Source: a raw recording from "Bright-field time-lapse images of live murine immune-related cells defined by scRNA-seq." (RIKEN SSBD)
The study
The depositors filmed single live mouse cells in bright field (Nikon Ti2-E, 20x objective), then isolated each with an automated cell picker and assigned its type by single-cell RNA sequencing. One set covers three cell lines (T cell, leukemia, hematopoietic progenitor); the other covers primary peripheral blood mononuclear cells (CD4+ T, CD8+ T and B cells).

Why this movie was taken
It is one of many in the collection, which pairs live images of single cells with sequencing-defined types. It shows one primary blood CD4+ T cell. There is no fluorescent marker: grey levels are optical contrast and depend on focus. It is a single view in one focal plane, 30 frames, 1 min apart, 0 to 29 min. The field is 32 x 32 µm, enlarged 4x (bicubic) from 100 x 100 pixels to 0.08 µm per pixel as shown, so fine detail is limited; contrast is fixed and no frames were dropped or averaged. The crop appears to be re-centred on the cell (inferred), so travel cannot be read from position, and surrounding objects may shift. No treatment, stimulus or control is recorded; medium, temperature and substrate are unknown.

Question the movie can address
What, if anything, changes in the cell's outline, size, internal texture or surroundings over 29 min?

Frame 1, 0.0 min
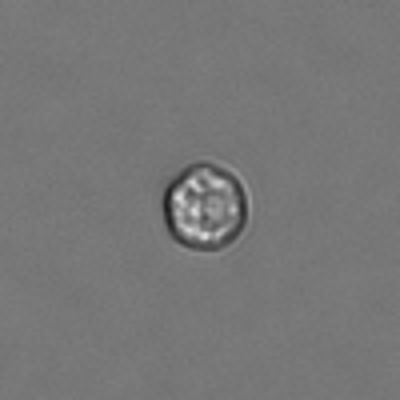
A CD4+ T cell from mouse blood is a small, mostly quiescent lymphocyte. A large nucleus packed with condensed chromatin fills most of it, leaving a thin shell of cytoplasm with a few mitochondria, lysosomes and the centrosome. Beneath the membrane, an actomyosin cortex, linked to the membrane by ERM proteins, sets surface tension. In other work, circulating T cells stay round and covered in short microvilli, then polarise into a leading edge and a rear uropod when chemokines, integrin ligands or antigen-receptor signals act on them. No stimulus is recorded here, so the movie asks what the cell's cortex and contents do on their own over half an hour.

At the start the cell looks resting and unpolarised. It is about 7 µm across, the size expected of an unactivated lymphocyte rather than an enlarging blast, and it has no lamellipodium, uropod or large bleb. Its outline is slightly angular, with a shallow flattening on one shoulder, so cortical tension is probably a little uneven. The interior is coarsely mottled around a smoother off-centre patch; chromatin clumps, organelles and surface folds could all contribute, and without a label I cannot separate them. The intact, sharp border suggests a live cell. It has no neighbour in view.

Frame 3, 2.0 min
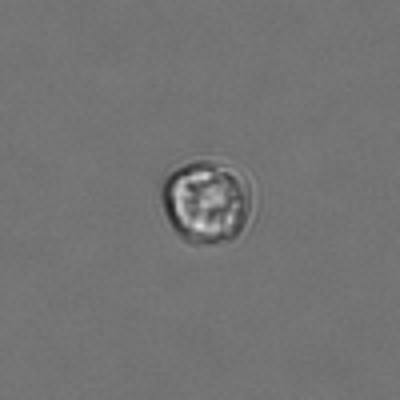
The T cell's cortex is not static: within a minute it begins remodelling one flank, and the change persists to the next frame. The heavy, continuous border opens at a small notch, and beyond it the flank carries a pale, thin margin outside a darker, scalloped inner line. This probably means a shallow, organelle-poor bulge of cytoplasm. It could be a low bleb, where membrane lifts off the cortex and fluid fills the gap, or a thin actin-driven lamella. The smooth front and lack of extension favour neither strongly, and a tilt of the cell or focus shift could widen the rim halo.

The opposite side keeps its firm border, and the earlier shoulder flattening has rounded out. The cell is also displaced about 11 µm against the faint, fixed background pattern in these two minutes, although the crop keeps it centred. With no polarised shape to drive it, it is probably loosely held and carried by fluid, though drift of the stage would look the same.

The interior has rearranged, with a dark bar appearing briefly and then a broader, paler central patch. Rolling of a loose cell could do this, perhaps along with organelle movement. Its diameter stays near 7 µm, so there is no clear swelling or spreading.

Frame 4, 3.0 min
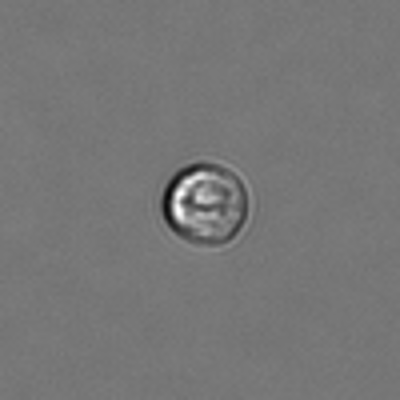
The T cell has returned to a nearly round shape within a minute, so the flank change was transient and did not start a lasting polarity. The notch, pale margin and scalloped inner line are gone, and one smooth, continuous border now runs around that side. In other cells, a bleb ends this way when actin and ERM proteins rebuild a cortex under the lifted membrane and myosin II pulls it back, typically within a minute or two. That timing fits here, but a thin lamella could also have withdrawn, or the cell may have rolled the feature out of the focal plane.

Rolling or a focus change remains likely because the interior has changed too: a dark, curved band now crosses the cell beneath a pale patch. It could be a nuclear fold, chromatin edge or surface crease. A short flat facet remains on one lower flank, so the outline is still slightly uneven. The diameter stays near 7 µm, with no sign of swelling or spreading.

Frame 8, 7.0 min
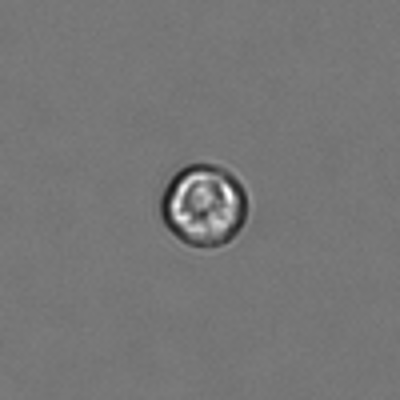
The T cell's cortex keeps deforming and recovering, so the smooth outline at 3 min was a pause in the activity rather than its end. Within a minute one flank bulges, with a dim margin outside a scalloped inner line. A minute later the cell is longer along a different axis, with a shallow, notched bulge about a quarter-turn away. A broad, finely textured flank then returns near the first site, and by 7 min a firm border encircles a nearly round, slightly angular cell.

Bulges that recover within a minute or two fit low blebs, where local cortical weakening lets cytoplasm push out before actomyosin contracts again; in other blebbing cells retraction takes 1 to 2 min [PMC4632591]. Small actin-driven ruffles could look similar.

A rounded grey body inside a bright ring keeps its place from 4 to 7 min, while the cell is displaced about 17 µm against the background pattern. A 7 µm cell rolling that far without slipping would make most of a full turn, so here it slid, floated or drifted with the stage, and rolling cannot be the full explanation for its earlier changes. The bulges build no stable front or uropod, and the diameter remains near 7 µm.

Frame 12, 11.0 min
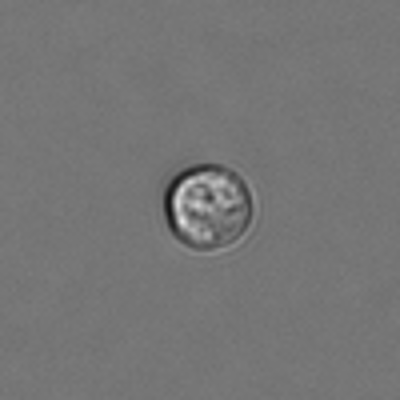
The T cell's cortex keeps cycling between tightening and yielding, and at 11 min one flank has bulged out again. At 8 min the cell is slightly narrowed, with a shallow indentation on one shoulder. A minute later a dim margin lies outside a scalloped inner line on the opposite flank. By 10 min that margin has narrowed and the cell is angular, with straight facets meeting at a blunt corner, then one facet rounds out into a broad, smooth bulge with a thin border.

A bulge replacing a flattened edge within a minute probably means contractile tension pushed cytoplasm into a weaker stretch of cortex. Its fine grey texture, unlike the mottled interior, suggests fluid moved ahead of organelles and nucleus, as in a broad bleb; a low lamella remains possible. This side has had the lighter border since early on, so uneven lighting probably exaggerates its thinness.

The cell's displacement against the background pattern also roughly doubles, to about 11 µm per minute. Naive T cells swim at about 6 µm/min and crawl at about 14 µm/min when polarised [PMC10562802]; this one has no front or uropod, so it was more likely carried, or the stage drifted. The ringed grey body is no longer recognisable from 9 min, so rolling or focus drift regains weight. Diameter stays near 7 µm, without clear swelling.

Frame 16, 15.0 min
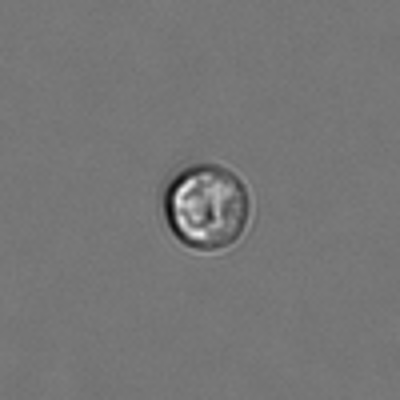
The T cell's cortex goes through its clearest bulge-and-recover cycle so far, then rounds up again. By 12 min the broad bulge has drawn in and the cell tapers toward that flank, with one flattened shoulder and a faint, pale margin opening on an adjacent side. A minute later that side carries a blunt bulge, set off by a sharp notch and a dark inner line. The notch is gone by 14 min, leaving a slightly elongated cell with flat facets, about 7.2 by 6.4 µm, and by 15 min the border is smooth and nearly round.

Local cortical yielding followed by actomyosin recontraction would explain this timing. This bulge has mottled contents, unlike the finely textured one at 11 min, so some organelles may have entered it, although surface folds could look similar.

A pale patch edged by a dark, curved line, possibly a nuclear fold, keeps its place from 13 to 14 min while the outline changes, which argues against rolling in that minute. By 15 min the pattern has altered and the match is doubtful. The displacement has meanwhile slowed to about 2.5 µm per minute, so the bulging does not depend on fast travel. No lasting front or uropod forms, and the diameter remains near 7 µm.

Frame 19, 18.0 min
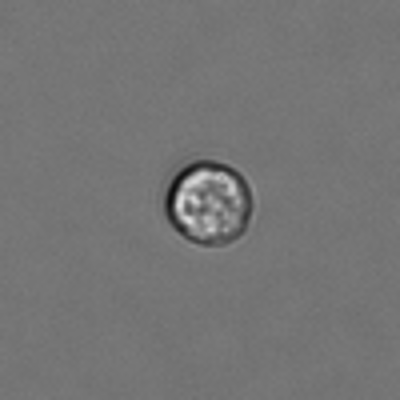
The T cell's cortex runs through another squeeze, yield and recovery, in the same order as at 10 to 12 min. By 16 min the cell has lengthened to about 7.4 by 6.6 µm and turned angular, with a blunt corner above a flattened, slightly inward flank. A minute later that flank bulges out below a sharp notch, with a dim margin beyond a scalloped inner line, and by 18 min a firm border has closed over it and the cell is nearly round.

A flank that flattens and then bulges again suggests local contraction followed by weakening or release of the cortex, with cytoplasm filling the space. A low bleb fits best, though a ruffle remains possible. The opposite flank stays smooth throughout, so the activity looks local, although that flank's consistently heavier border, probably in part a lighting effect, could hide a faint margin.

The pale patch and curved line are lost from 16 min, leaving coarse mottling; rolling, internal movement or a focus shift could explain this. The cell still measures about 7 µm when rounded, and builds no lasting front.

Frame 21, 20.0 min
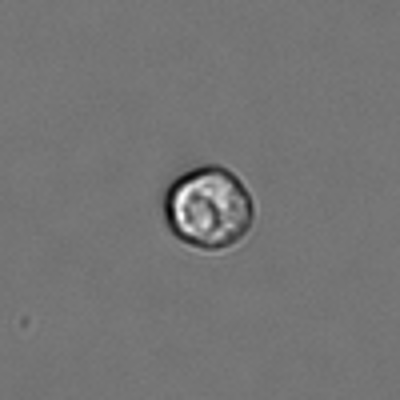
The T cell's cortex holds its rounded shape for about a minute, then tightens unevenly again. At 19 min the border is smooth and nearly circular, but it has darkened all round, which points to a focus or height change. By 20 min several stretches have flattened into facets that meet at blunt corners, while the flank between two of them stays rounded, with a thinner border and finer grey contents. Actomyosin tension pulling some stretches straighter than others would explain the facets, with cytoplasm displaced toward the less contracted flank. At 10 min a similar angular shape came just before a bulge, but here there is no notch or separate pale margin, so I would not call this a bleb yet.

Inside, a grey, rounded area at 19 min becomes a sharper oval about 3 µm across, edged by a dark, curved line. It loosely resembles the pale patch and line of 13 to 14 min, but the match is too weak to call it the same structure; a nuclear fold or lobe is one possibility. The cell is displaced about 20 µm against the background pattern in these two minutes, the faster pace of 7 to 11 min again, so turning or a height change could bring new features into focus. Its diameter stays near 7 µm, with no lasting polarity.

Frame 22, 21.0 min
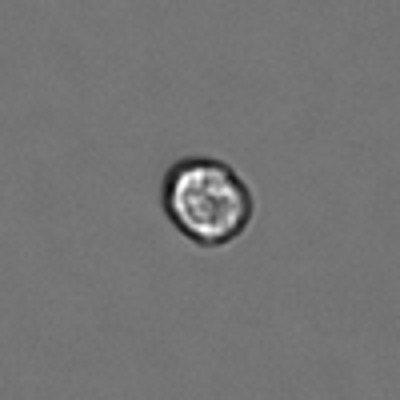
The T cell is drawn out further than at any earlier time, to about 7.6 by 6.4 µm from 7.1 by 6.6 µm a minute before, so its uneven tension has led to elongation rather than to a distinct, notched bulge. The rounded, thin-bordered flank has drawn into a firmer border, while the neighbouring straight shoulder now dips into a shallow indentation. A long facet on the opposite lower side lies nearly parallel to the long axis. Actomyosin contraction across the cell, pinching the shoulder and flattening the facing side, could push cytoplasm toward both ends; the indentation could also mark the edge of a low bulge just starting or withdrawing. There is no scalloped inner line, and the border is broad and soft at one end of the cell, so a bleb is not clearly supported.

The border remains heavy around nearly the whole cell, as it has been since 19 min. That suggests a continuing focus or height change and weakens the case for cortical reinforcement on any one flank. The same shift, or rolling, could explain why the sharp oval and its curved edge have given way to coarse mottling. The cell is still being displaced at about 12 µm per minute, but the long axis has formed no front or uropod to show that it is crawling.

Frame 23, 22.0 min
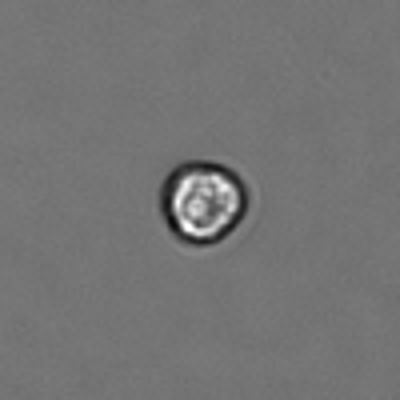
The T cell's cortex releases the pinch seen at 21 min and rounds up without a distinct bulge. The shoulder indentation has filled out into a smooth curve and the long lower facet has rounded, while the neighbouring lower flank is now straighter. Relaxation of local actomyosin tension, with cytoplasm flowing back beneath the shoulder, would explain this. Withdrawal of a low bulge beside the indentation remains possible, as does a small turn of the cell.

The heavy border persists, so the smoother outline is probably not a focus effect alone. The faint outer ring has changed, however, and is more likely an optical halo than a membrane extension.

Inside, a pale, rounded body about 1.5 µm across now stands out beside a darker area. It could be a vacuole, a nuclear feature or a surface fold, newly in focus or turned into view; one frame cannot show that it formed now. The cell remains about 7 µm across and unpolarised.

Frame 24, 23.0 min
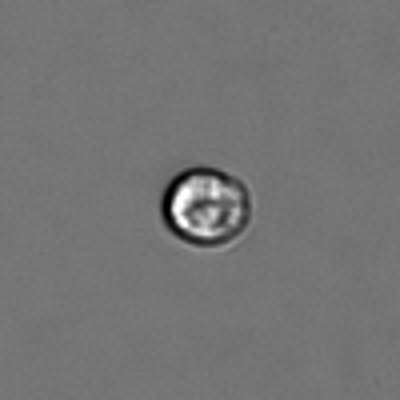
The T cell's cortex yields again on one flank, so the rounding at 22 min was another brief pause. A low, broad bulge now spans the side that includes the previously straight lower flank. A shallow notch marks its upper end, and its border is thinner and fainter. The cell has narrowed to about 6.3 µm across the bulge's axis while staying about 7.1 µm along it, as expected if cortical tension squeezes cytoplasm toward a weaker stretch. A low bleb fits this best, though a small ruffle is possible.

The opposite border has darkened as this one faded, so a uniform focus shift cannot explain the difference. However, this is the same light-and-heavy pattern the cell showed for most of the movie before 21 min, so uneven lighting or tilt probably adds to the thin border, and the notch and narrowing are the better evidence. Unlike the clear, finely textured bulge at 11 min, this one holds mottled material close to its edge.

The pale body of 22 min is no longer recognisable, which weakens the idea of a stable vacuole. A dark, arched band over a paler area replaces it, resembling the possible nuclear fold seen at 3 min; turning or internal movement could bring it into view.

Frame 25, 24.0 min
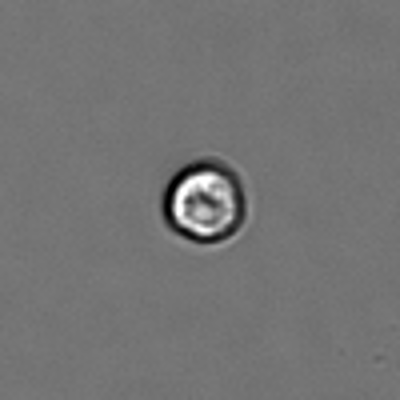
The T cell draws in the bulge of 23 min within a minute, while a neighbouring flank may begin to yield. The notch has closed, a heavier border now runs around the formerly thin-bordered side, and the sharply bordered body has become nearly round, about 6.5 µm across, having shortened from about 7.1 µm along the bulge's axis. Actomyosin recontraction of a low bleb would explain this; a turning cell could also hide its long axis.

Beyond the notch's former site, a thin, dim crescent lies outside the dark border. It may be a new shallow bleb or ruffle, or membrane out of focus. Only with this crescent counted does the cell still reach about 7 µm, so the withdrawn cytoplasm may have moved there, but one focal plane cannot show that volume was kept. On the opposite lower flank, a shallow dent suggests local tightening.

A pale, rounded body about 1.5 µm across, beneath a dark bar, resembles the one at 22 min. Its loss at 23 min was therefore weaker evidence against a lasting structure than I suggested, although its identity remains open.

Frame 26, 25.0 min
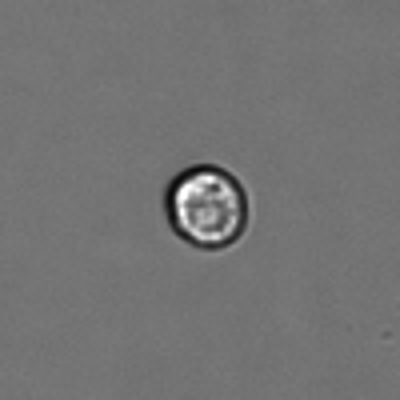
The T cell has closed off the flank that began to yield at 24 min, so that crescent did not grow into a full bulge. A smooth, continuous border now runs where the dim margin lay. A shallow bleb or ruffle withdrawing under renewed actomyosin tension would explain this, as would out-of-focus membrane returning to the focal plane. The dent on the opposite lower flank persists and the side above it has straightened, suggesting that local cortical tension there has outlasted the frame interval. The cell remains about 6.5 by 7 µm, with no clear swelling and no lasting front.

Inside, the pale, rounded body keeps roughly its place within a greyer area but is broader and less distinct, which favours a persisting structure over a passing fold. The dark bar above it has faded, and a compact dark spot just under 1 µm across appears nearer the border. It could be an organelle, chromatin or a surface fold; a small tilt or focus change could reveal it without any transport.

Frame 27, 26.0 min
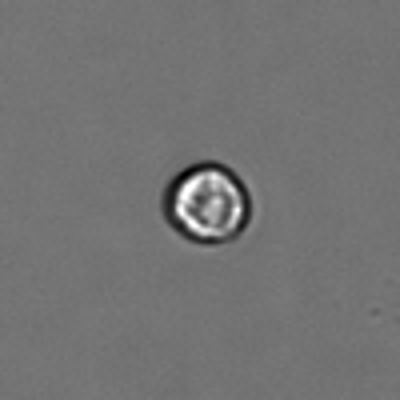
The T cell's cortex lets go of the tightened side seen at 25 min. The dent has mostly filled out, and the flank above it, straight a minute ago, now swells into a blunt, rounded corner with a broad, softer border. The cell has widened from about 6.5 to slightly over 7 µm on that axis while shortening slightly across it, as expected if relaxing actomyosin tension lets cytoplasm return. It does not require a clear volume gain. The opposite upper shoulder has straightened, and the border fades over a short stretch of the lower flank beyond it. That could be a weak spot starting to yield, but without a notch or pale margin it is not yet a bleb, and tilt could thin the border too.

The pale body persists in roughly the same region but is now elongated, about 1.5 by 2.5 µm, between darker areas. Its changing shape suits a turning nuclear fold or lobe better than a round vacuole. The compact dark spot is gone from its former place, so it probably reflected orientation or focus.

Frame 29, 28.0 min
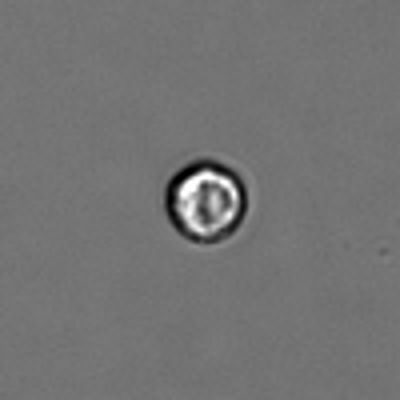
The T cell's weak lower flank does yield, as the faded border at 26 min hinted, and the cell then recovers within another minute. By 27 min the blunt corner has drawn in, the cell has narrowed from about 7 to 6.6 µm while lengthening slightly across that axis, to nearly 7 µm, and a small, blunt bulge with a shallow notch beside it occupies the faded stretch. Actomyosin tension returning on the swollen side could push cytoplasm toward the weaker cortex. A low bleb fits best, although tilt or a small ruffle remains possible.

By 28 min the bulge and notch are gone and the cell is nearly round, about 6.6 µm across, with slight facets. The border is still thinner and uneven on the lower flank. Cortical repair may be incomplete there, but this side has had a lighter border in most frames, so lighting or focus explains it at least as well.

The pale body is fainter and mottled at 27 min but keeps its place between the same two dark areas, and at 28 min it is a narrow pale strip between dark bands. A structure that persists while changing shape suits a turning nuclear fold or lobe, but does not identify it. The displacement has slowed to between 1 and 4 µm per minute, so the interior may simply be turning less.

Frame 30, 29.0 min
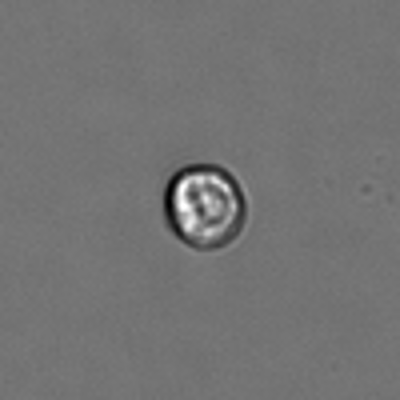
The T cell's lower flank, where the border was still thin at 28 min, appears to yield again. A broad, finely textured grey margin now lies outside the bright inner edge on that flank, the side next to it has straightened, and the cell has gone from nearly round to about 7.1 by 6.4 µm. Local actomyosin tension could be pushing organelle-poor cytoplasm beneath weakened cortex, as in a low bleb. There is no notch, however, the border has softened along much of the cell, and this side has looked lighter in most frames, so a height change and lighting probably add to the effect. The repeat does not by itself show that the cortex there was left unrepaired. A faint crescent outside the straightened side could be a small ruffle or out-of-focus membrane.

Inside, the pale strip has widened into a rounded area bounded by a dark, curved line. It recalls the oval at 20 min in type, but the two patterns do not match closely, so a recurring nuclear fold is only a possibility.

The cell ends near 7 µm across and unpolarised. Over 29 min it repeatedly deformed and recovered, without clear growth, spreading or a lasting front, while being displaced roughly 160 µm against the background pattern along a nearly straight path.

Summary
A CD4+ T cell keeps its shape through a balance: an actomyosin cortex squeezes the cell, cytoplasmic pressure pushes back, and ERM proteins hold the membrane to the cortex. Here that balance probably failed and recovered locally many times, although no molecule was labelled. The cell began about 7 µm across, slightly angular and unpolarised. One flank opened at 1 to 2 min and was smooth again by 3 min. Further bulges followed between 4 and 6 min, then at 9, 11, 13, 17, 23 and 27 min, mostly on one half of the cell and most of them drawn in within a minute or two, as blebs are in other cells [PMC4632591]. Flattened or angular outlines came before some bulges (10 to 11 and 16 to 17 min), but the angular cell at 20 min instead became the most elongated of the movie at 21 min, 7.6 by 6.4 µm with an indented shoulder, and rounded by 22 min. From 25 to 27 min, narrowing on one axis came with lengthening on another, suggesting displaced cytoplasm. At 29 min a lower flank appeared to yield again. No uropod or lasting front formed. Meanwhile the cell was displaced about 160 µm against a fixed background pattern, at 1 to 12 µm per minute.

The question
The movie answers this partly. The outline clearly changes: compare the broad, thin-bordered bulge at 11 min, the elongated cell with an indented shoulder at 21 min, the dented lower flank at 24 min and the grey margin at 29 min. Size does not clearly change: the mean width stays about 6.6 to 7 µm and the outlined area varies by about 3% without growth, but one plane cannot measure volume, and the outline depends on focus. Internal texture changes in most frames, though it holds from 4 to 7, 13 to 14 and 26 to 28 min; rolling, tilt and focus cannot be separated from real movement elsewhere. The surroundings stay free of other cells. Specks at 16, 20 and 24 to 29 min are fixed marks rather than drifting debris: from 24 min they keep their spacing and shift with the background pattern. That pattern shows displacement although the crop is centred, but not whether the cell crawled, was carried by fluid or moved with the stage. Bleb versus ruffle remains unresolved.

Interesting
1. Flattening sometimes precedes bulging (10 to 11, 16 to 17 min), but not at 20 to 22 min. Local contraction might weaken or detach nearby cortex, or a flattened, inward membrane might be pulled off by its own tension, since blebs in Dictyostelium favour concave edges [PMC5532237]. Most bulges lie on the half where the border is usually lighter; another cell from the same plate is shaded the same way, so lighting exaggerates some of them. I am moderately confident that the shape changes are real, but less sure of this order or its cause. Filming F-actin, membrane and myosin II every few seconds, with and without blebbistatin, would test it.

2. The cell covers about 160 µm, nearly straight, in two fast spells of about 11 µm per minute (7 to 11 and 18 to 22 min) and slower ones, yet stays round. Naive T cells that swim or crawl at such speeds are polarised [PMC10562802]. Two CD4+ T cells filmed on other plates head the same way, while a filmed B cell hardly moves. Passive carriage by a current is therefore my best guess, with stage drift or weak motility possible. The ringed body that kept its place from 4 to 7 min shows that it need not roll. Beads fixed to and floating above the dish would decide.

3. The dark border grows heavier from 19 min, is heaviest at 24 and 27 to 28 min, and partly thins by 29 min. The cell may have risen or loosened its attachment, but focus drift is at least as likely. Pale areas edged by a dark line (13 to 14, 20, 24 to 29 min) could be a nuclear fold or lobe, but the patterns do not match well enough to be called one structure. DNA and lamin labels in z-stacks, with interference reflection for contact, would settle both.

